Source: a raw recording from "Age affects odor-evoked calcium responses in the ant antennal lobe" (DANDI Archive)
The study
The authors image the antennal lobe of living clonal raider ant workers (Ooceraea biroi) about two weeks old (nurse-like) or two months old (forager-like), to test whether odour coding differs with age. Ants receive one of five general odorants or two alarm pheromones, at 3% or 48% in paraffin oil, or the solvent.

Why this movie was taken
It is one of many recordings in that collection, not chosen for what it shows. A 61-day-old worker receives 3% ethanol, a general odorant, triggered from 2.4 to 7.4 s. GCaMP6s in Orco-positive olfactory sensory neurons reports calcium in their axons in the glomeruli. Right antennal lobe, two-photon; up is lateral, right is anterior. Top row: mean of 4 planes 25-70 µm deep; bottom row: mean of 4 planes 85-130 µm deep. Left: fluorescence, contrast set separately per row. Right: dF/F against the first 3 volumes (dark grey no change, brighter a rise, black a fall). 40 volumes, 1.21 s apart, 0-47.18 s; 0.385 µm per pixel. Only 8 of 33 planes are used, so some glomeruli are missed. Planes are aligned in x and y only; depth motion (mottling, flicker) and bleaching (slow dimming) are uncorrected.

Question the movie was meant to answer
Does calcium change in the lobe around the ethanol stimulus, and if so where, when and for how long?

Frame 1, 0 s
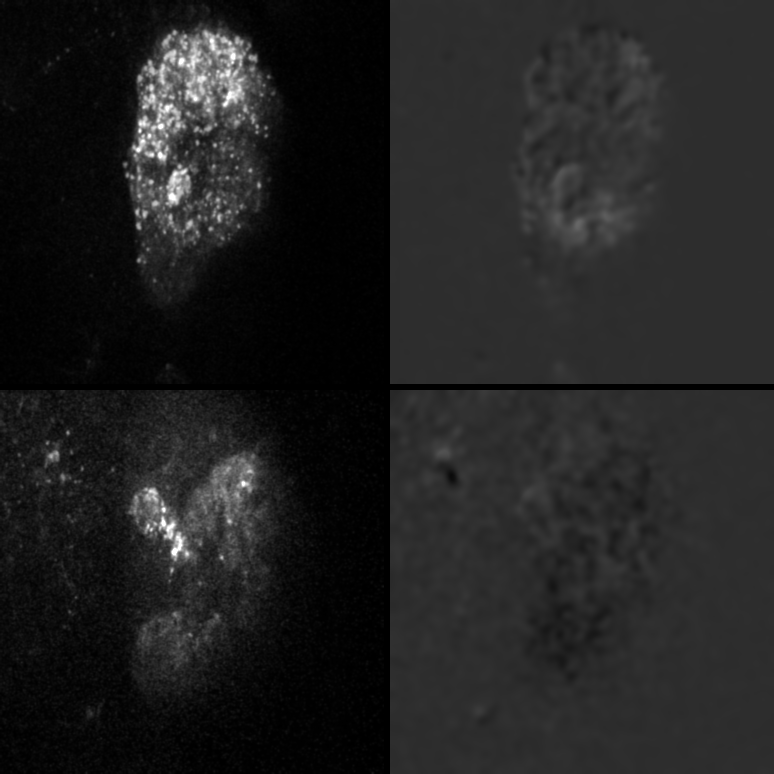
The axon terminals of olfactory sensory neurons fill this antennal lobe and give all the signal here; the projection neurons and local interneurons they contact are unlabelled. In ants, sensory neurons expressing the same odorant receptor generally converge on the same glomerulus, and this species has about 500, the top of the 270-500 range reported for female ants [PMC11160473]. Odour binding opens receptor-Orco channels in the antenna, spikes travel down the axons, and calcium enters the terminals, driving transmitter release and brightening GCaMP6s. An odour is therefore read out as a set of active glomeruli. The test is whether 3% ethanol, a dilute general odorant, recruits any in this forager-aged worker.

The lobe is now unstimulated, with 2.4 s to go before the trigger. Resting fluorescence shows where labelled axons lie, not which are firing: shallow terminals are densely punctate, especially laterally, with one compact bright glomerulus toward the posterior edge. Deeper, a small posterior glomerulus joins a bright strand, probably an axon bundle, beside dimmer lateral and medial neuropil.

The dF/F is not quite flat. Shallow terminals sit about 5% above baseline on average, from nearly nothing at the lateral rim to about 16% medially, while the deep medial neuropil sits about 7% below. A smooth gradient with opposite signs at the two depths suggests slight depth movement rather than spontaneous firing, particularly as this volume is part of its own baseline.

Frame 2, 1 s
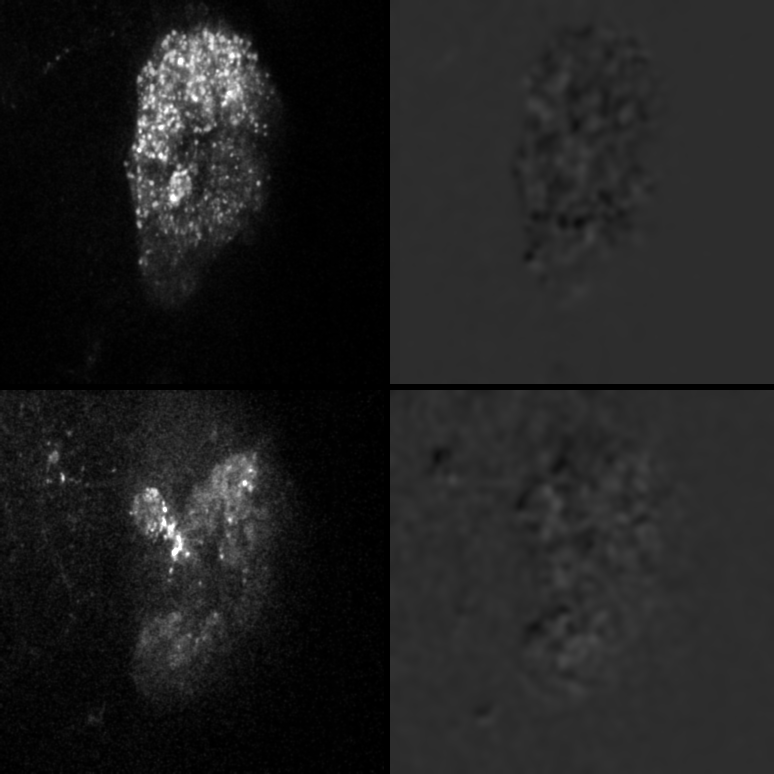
The sensory terminals are still at rest, about a second before the trigger, and no glomerulus has switched on. The medial shallow neuropil that looked raised in the first volume is now mottled with small falls, while the deep medial neuropil has gone from a faint fall to patchy, faint rises. Such opposite swings at the two depths support the depth-movement reading: the lobe probably shifted slightly, as brain tissue does in a living ant, carrying different puncta through the sampled planes. Terminals firing together would instead brighten as a coherent, glomerulus-sized patch, and GCaMP6s decays slowly enough that a strong burst should outlast one volume.

The compact posterior glomerulus keeps its shape but dims by about 10%, little more than the shallow terminals as a whole, and the deep bright strand stays steady, so neither shows a calcium change of its own. This volume is also part of the baseline, so these swings mainly set the noise level that any ethanol response must exceed.

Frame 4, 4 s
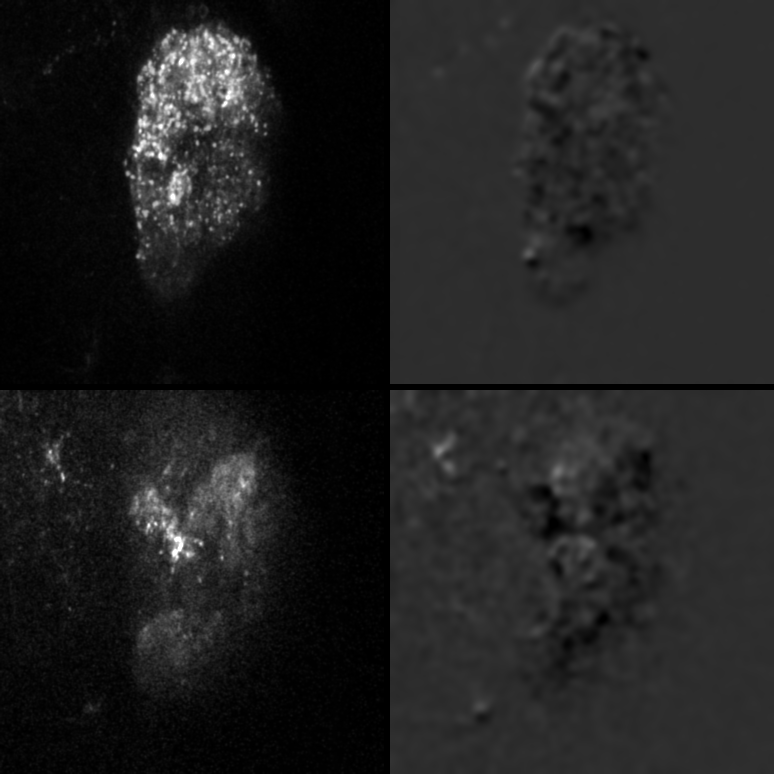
The sensory terminals show no clear ethanol response about 1.2 s after the trigger, although the lobe itself has probably moved in depth. In the deep neuropil, rises and falls now lie side by side: the posterior glomerulus and its adjoining strand lose signal along one edge while a small patch just lateral gains it, and a faint ring-like rise appears medial to the strand. The anatomy changes too. The glomerulus loses its rounded outline, the anterior-lateral and medial neuropil lose puncta, and a branched process outside the lobe, visible from the start, becomes brighter and more sharply branched. Calcium entry would brighten terminals in place; it would not redraw them, so tissue displacement explains most of this. The shift was already under way at 2 s, when the trigger had only just fired.

This is the first volume outside the baseline, which partly explains the stronger contrast. The shallow terminals show mostly scattered falls, and their compact glomerulus does not brighten. Odour may still be travelling to the antenna: in another recording of this ant, the response to 3% 3-hexanone became clear only at about 5 s. A weak response in the deep patches cannot be excluded; persistence in place would favour one.

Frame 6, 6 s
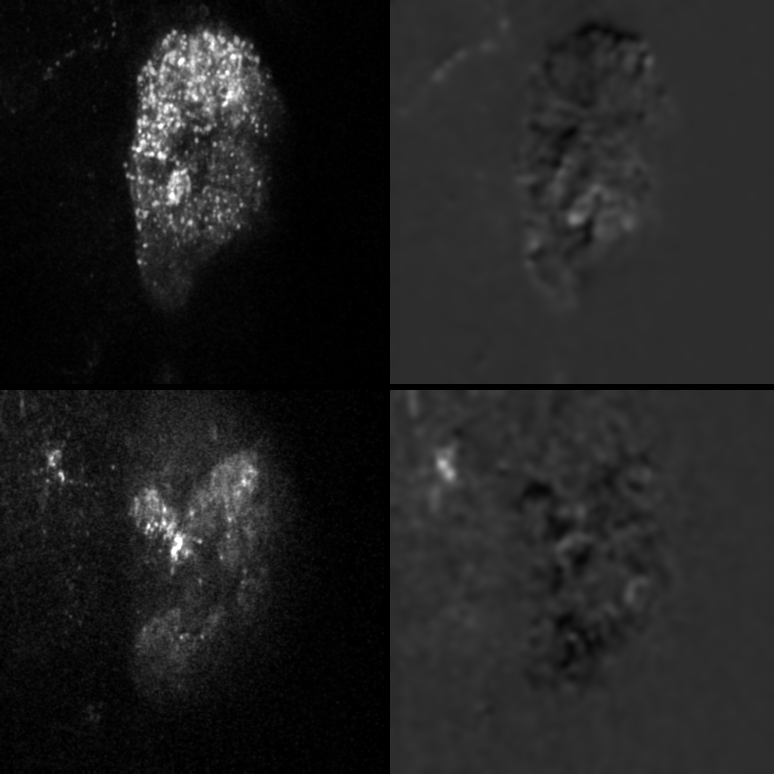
The sensory terminals now show their first candidate for an ethanol response, in the shallow medial neuropil about 3.6 s after the trigger, but it coincides with another jump of the tissue. The lobe changed little at 5 s; then at 6 s a curved patch rose to about a third above baseline, and a broader area just anterior to it rose more weakly, where falls had dominated. Calcium entering the terminals of a few neighbouring glomeruli could do this.

Against it, the same medial neuropil was already raised in the first volume, before any odour. The lobe's lateral rim darkened in the same volume as the new rise, and the deep anatomy was redrawn: the posterior glomerulus is rounded again and a row of puncta appears medially. A thin process outside the lobe, which began brightening at 4 s, now stands out along its length, and the deep branched process outside the lobe brightens more than the candidate. Displacement is therefore probably a large part of the change.

The deep patch lateral to the glomerulus lasted through 5 s but vanished with this jump, which favours movement over odour-driven calcium there. The compact shallow glomerulus stays steady. If the medial rise is a response, it should hold its place while the tissue stays still.

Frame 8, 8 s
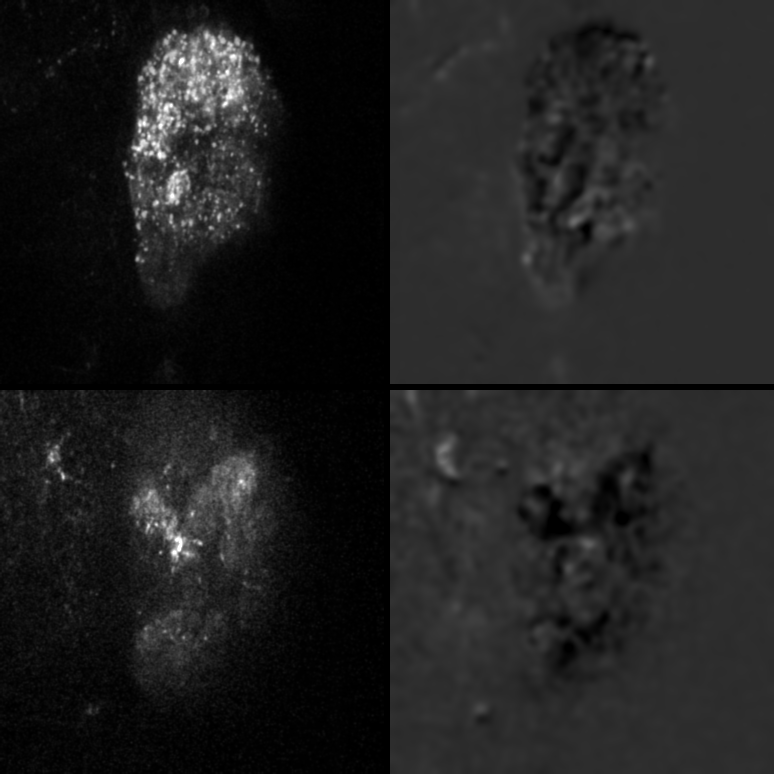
The sensory terminals still give no convincing ethanol response as the trigger ends at 7.4 s, and the shallow medial candidate is already fading. The curved patch stays raised at 7 s while the area anterior to it weakens; by 8 s the patch itself is thinner and fainter, near a fifth above baseline. Decay of a weak response could look like this. However, the thin process outside the lobe, which started to brighten before the candidate did, fades alongside it, so a shared shift in depth is more likely. In another recording of this ant, 3% 3-hexanone held one deep anterior glomerulus about 60-80% above baseline at this stage, so these terminals can show a strong, lasting odour response.

The deep neuropil mainly loses signal: falls spread over the posterior glomerulus and the anterior-lateral neuropil, while the medial fall peaks at 7 s and then partly recovers. The small rise just lateral to the posterior glomerulus returns at 7 s, so it comes and goes with the jumps. Odours can suppress resting firing in some insect sensory neurons, and presynaptic inhibition can shape their terminal activity, as in Drosophila [PMC4994068]. Here, though, puncta disappear and outlines change as the falls spread, and the branched process outside the lobe changes too, so tissue leaving the sampled planes is the simpler explanation.

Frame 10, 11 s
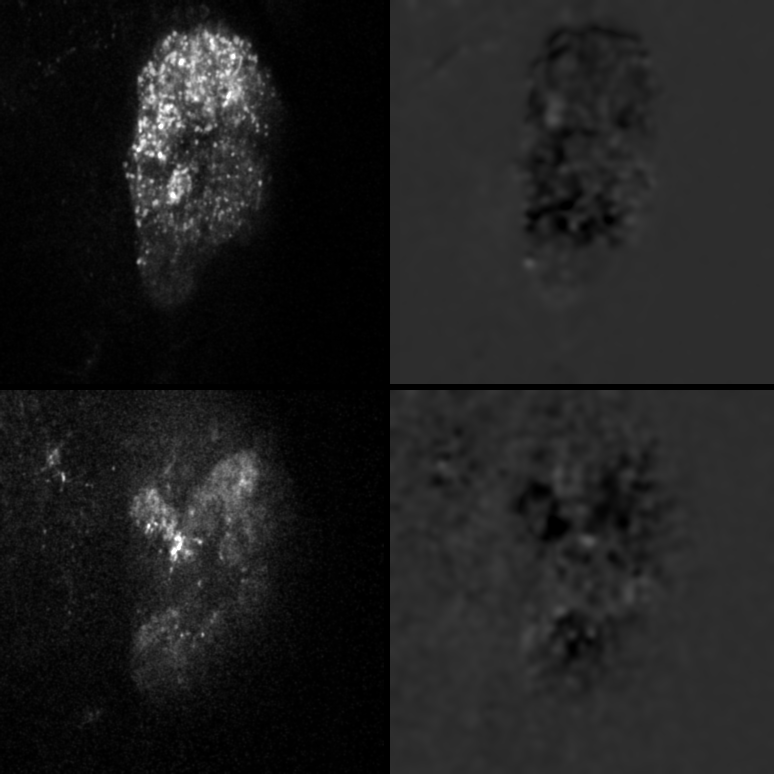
The sensory terminals still show no sustained ethanol response about 3.7 s after the trigger ended, and the shallow medial candidate has now effectively failed its test. A remnant of the rise survived at 10 s beside sharp falls, then by 11 s broad, patchy falls had replaced it. A real response decaying in GCaMP6s should sink back towards baseline; it should not drop a wide area below baseline in a single volume.

The processes outside the lobe point the same way: the shallow one fades to baseline, and the deep branched one loses its rise as its shape changes. The tissue has probably shifted again, perhaps partly back towards its starting depth.

Suppressed firing or presynaptic inhibition after odour offset could also lower terminal calcium, but neither would alter processes outside the lobe. In the deep neuropil, the fall over the posterior glomerulus deepens at 10 s and partly eases at 11 s, while the anterior-lateral fall persists. Their duration alone cannot separate inhibition from lasting displacement.

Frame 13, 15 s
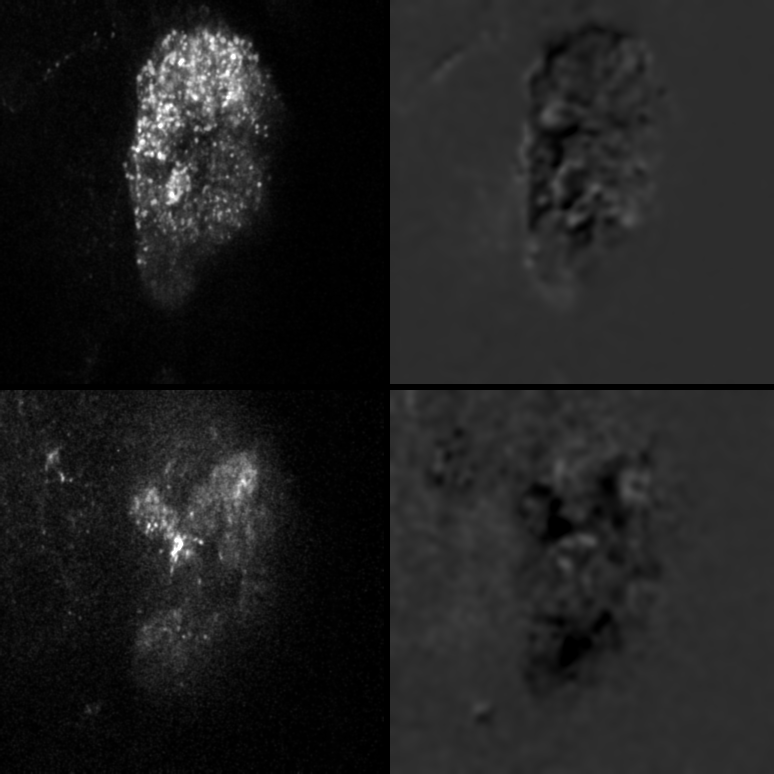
The sensory terminals still show no convincing ethanol response about 7 s after the trigger ended, but one small deep patch in the anterior-lateral neuropil deserves watching. It rises faintly at 12 s, then becomes a clearer, roughly glomerulus-sized rise at 13 s that holds at 15 s. That persistence would suit GCaMP6s. However, it began nearly 10 s after trigger onset, late for a sensory response, and a strong fall lies beside it, so displaced axons remain likelier.

Other deep changes look like displacement too. An arc-shaped rise beside the bright strand resembles the ring seen at 4 s, perhaps because the tissue has returned to a similar depth, while the medial fall deepens.

In the shallow terminals, the broad falls weaken by 13 s, then at 15 s break into narrow paired rises and falls. The curved medial rise of 6 s returns in its old place at under half its former strength, with no odour being delivered. The posterior rim brightens in the same volume, and the thin process outside the lobe brightens further, so another tissue shift explains this better than calcium entry.

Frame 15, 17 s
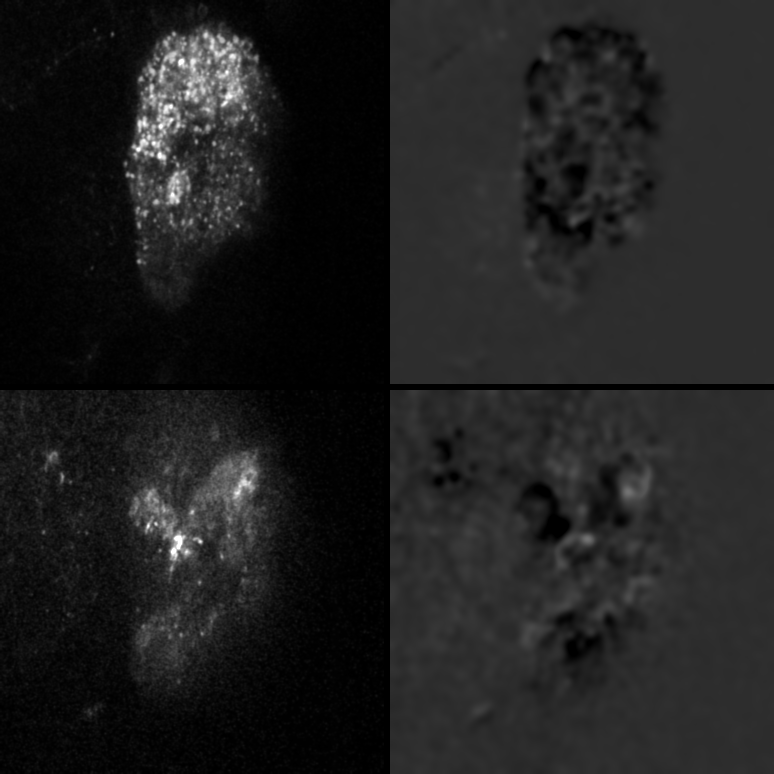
The sensory terminals still show no clear ethanol response almost 10 s after the trigger ended, and the anterior-lateral deep patch now looks more like displaced axons than active ones. It has lasted about four seconds since 13 s, which alone would suit GCaMP6s. However, it changes from a small ring at 16 s to a crescent along the outer edge at 17 s, while its bright axon segments are redrawn and the fall beside it persists. One active glomerulus would keep its outline.

The tissue probably shifted again at 17 s. The medial fall, intact at 16 s, shrinks as rises appear at its borders, and the posterior glomerulus darkens along one side in a crescent. Outside the lobe, the branched process loses signal and the thin shallow process drops from a rise to a slight fall.

In the shallow terminals, the paired rises and falls give way to patchy falls by 16 s, which then sharpen. Bleaching may add to them, but is too slow to explain the abrupt steps.

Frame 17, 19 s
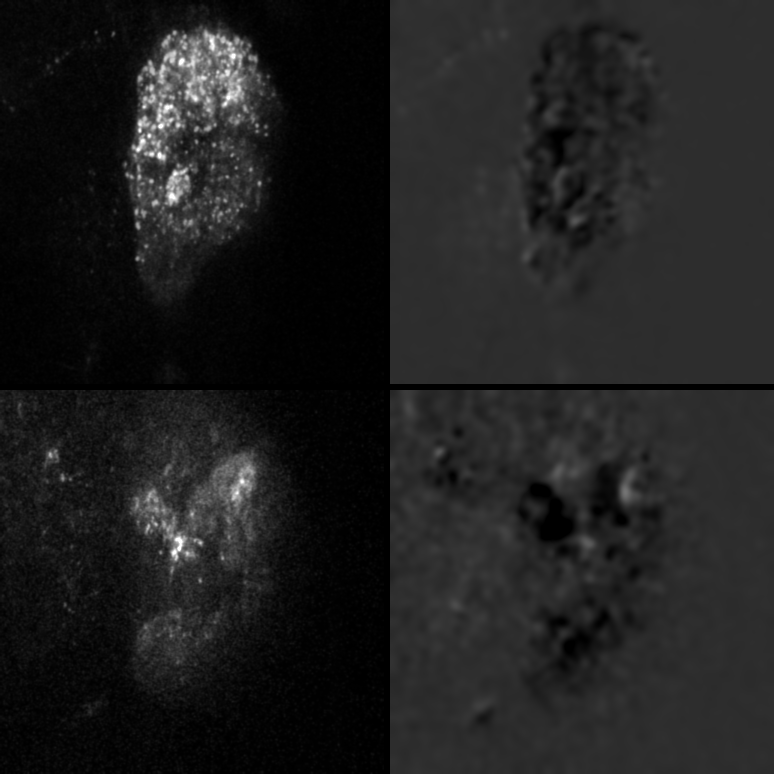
The sensory terminals still show no clear ethanol response about 12 s after the trigger ended, and the anterior-lateral deep patch further loses its claim to be an active glomerulus. Its rise lay mainly along the anterior edge at 17 s, narrowed to a compact streak at 18 s, then became a thin crescent curving around the posterior side by 19 s. Calcium decaying in one set of terminals should fade in place rather than switch edges.

The tissue has probably moved again. At 18 s the rises beside the bright strand and around the medial fall largely disappear, the medial neuropil loses puncta, and the thin process outside the lobe swings from a slight fall to a rise, weakening by 19 s.

The fall over the posterior glomerulus spreads from a crescent to most of its area. Lasting suppression of resting firing could contribute, but its rearranged puncta favour displacement. Shallow falls ease laterally while persisting posteriorly, so the terminals are not dimming uniformly, as bleaching alone would predict.

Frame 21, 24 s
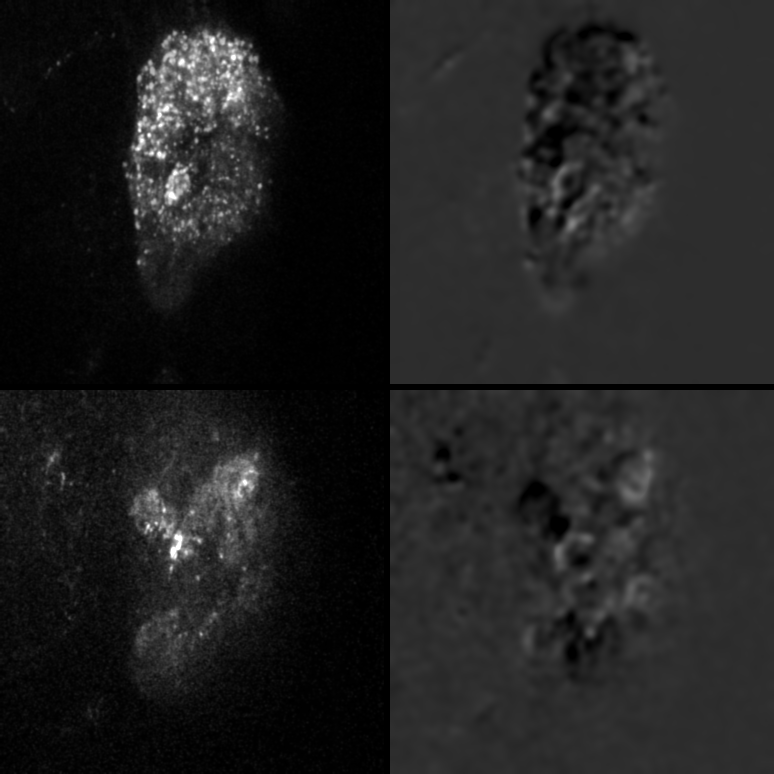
The sensory terminals still show no convincing ethanol response about 17 s after the trigger ended, and the deep changes look like axons moving back through the sampled depths. The fall over the posterior glomerulus stays strong to 22 s, then eases from 23 s as the glomerulus regains a clearer, rounded outline. Recovery from inhibition could restore its calcium, but probably not its shape, so displacement now better explains that long fall.

The anterior-lateral patch grows from a crescent into a broader rise, about 20% above baseline by 24 s, while its bright axons are redrawn as a loop. An arc beside the bright strand returns at 23 s, as at 4 and 15 s, and becomes a ring at 24 s, when another ring-like rise appears at the anterior edge. Late firing cannot be excluded there, but the shallow terminals switch in the same volume: lateral falls sharpen, narrow paired rises and falls return, and the anterior-medial rim brightens. The curved medial rise also jumps back to about a quarter above baseline, in the place of the 6 s candidate but without odour. A shift of the whole lobe is likelier.

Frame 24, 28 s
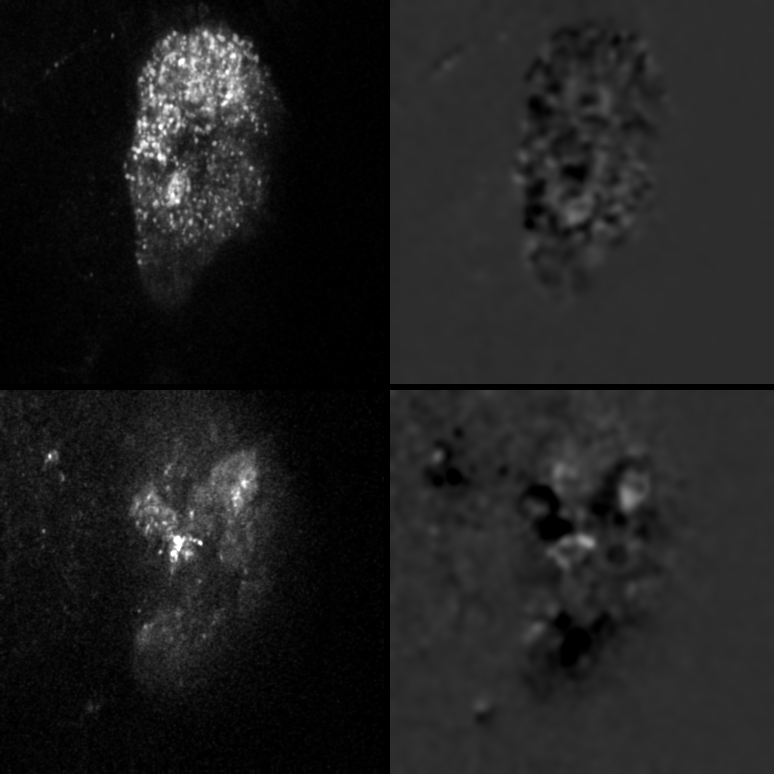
The sensory terminals still show no convincing ethanol response about 21 s after the trigger ended, and the late candidate at the deep anterior edge has weakened. Its ring-like rise held through 25 and 27 s, as slowly decaying calcium might, but almost disappeared at 28 s, when the deep neuropil changed pattern. That abrupt loss favours axons leaving the sampled depths, although brief spontaneous firing cannot be ruled out.

The tissue did not move uniformly. The shallow pattern switched at 25 s, when its falls eased, while the deep pattern held until 28 s. Then the medial fall deepens, the fall over the posterior glomerulus becomes patchier, the arc beside the bright strand sharpens into a small triangle, and the branched process outside the lobe is redrawn. A rise just lateral to the posterior glomerulus resembles the one at 4 s; its appearance so long after odour supports a depth effect there too. The anterior-lateral rise shrinks to a compact spot beside a new fall.

The shallow terminals become mottled by 28 s, yet the curved medial rise stays about a quarter to a third above baseline throughout. The compact glomerulus now pairs a lateral fall with a rise at its medial border, so even this steady landmark has probably shifted.

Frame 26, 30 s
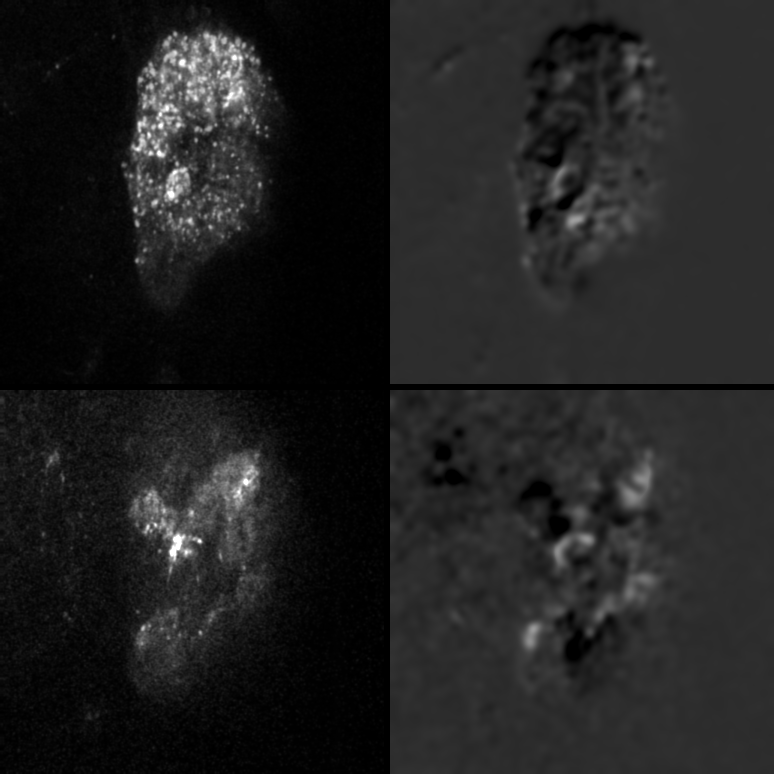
The sensory terminals still show no convincing ethanol response about 23 s after the trigger ended, although the curved medial rise in the shallow planes now reaches about half above baseline, stronger than the 6 s candidate in the same place. A rise that is larger without odour than with it argues that both come mainly from axons shifting in depth; spontaneous firing there is possible but would be a coincidence.

The deep anterior-edge candidate also looks tied to the lobe's depth. Its rise stayed weak at 29 s, then returned at 30 s just as the posterior glomerulus regained a rounded outline and its fall eased, the same pairing seen at 24 s. Spontaneous firing could recur, but it would not restore a glomerulus's shape. The rise lateral to the posterior glomerulus disappears, the triangle beside the bright strand opens into an arc, and the anterior-lateral spot broadens into a crescent. A compact rise strengthens at the posterior edge of the medial neuropil, where axons look sharper.

In the rest of the shallow terminals, the lateral rim darkens as a continuous band while the anterior-lateral border brightens. The compact glomerulus becomes more sharply outlined, with a rise on one border and falls on others, which suggests movement rather than calcium entry.

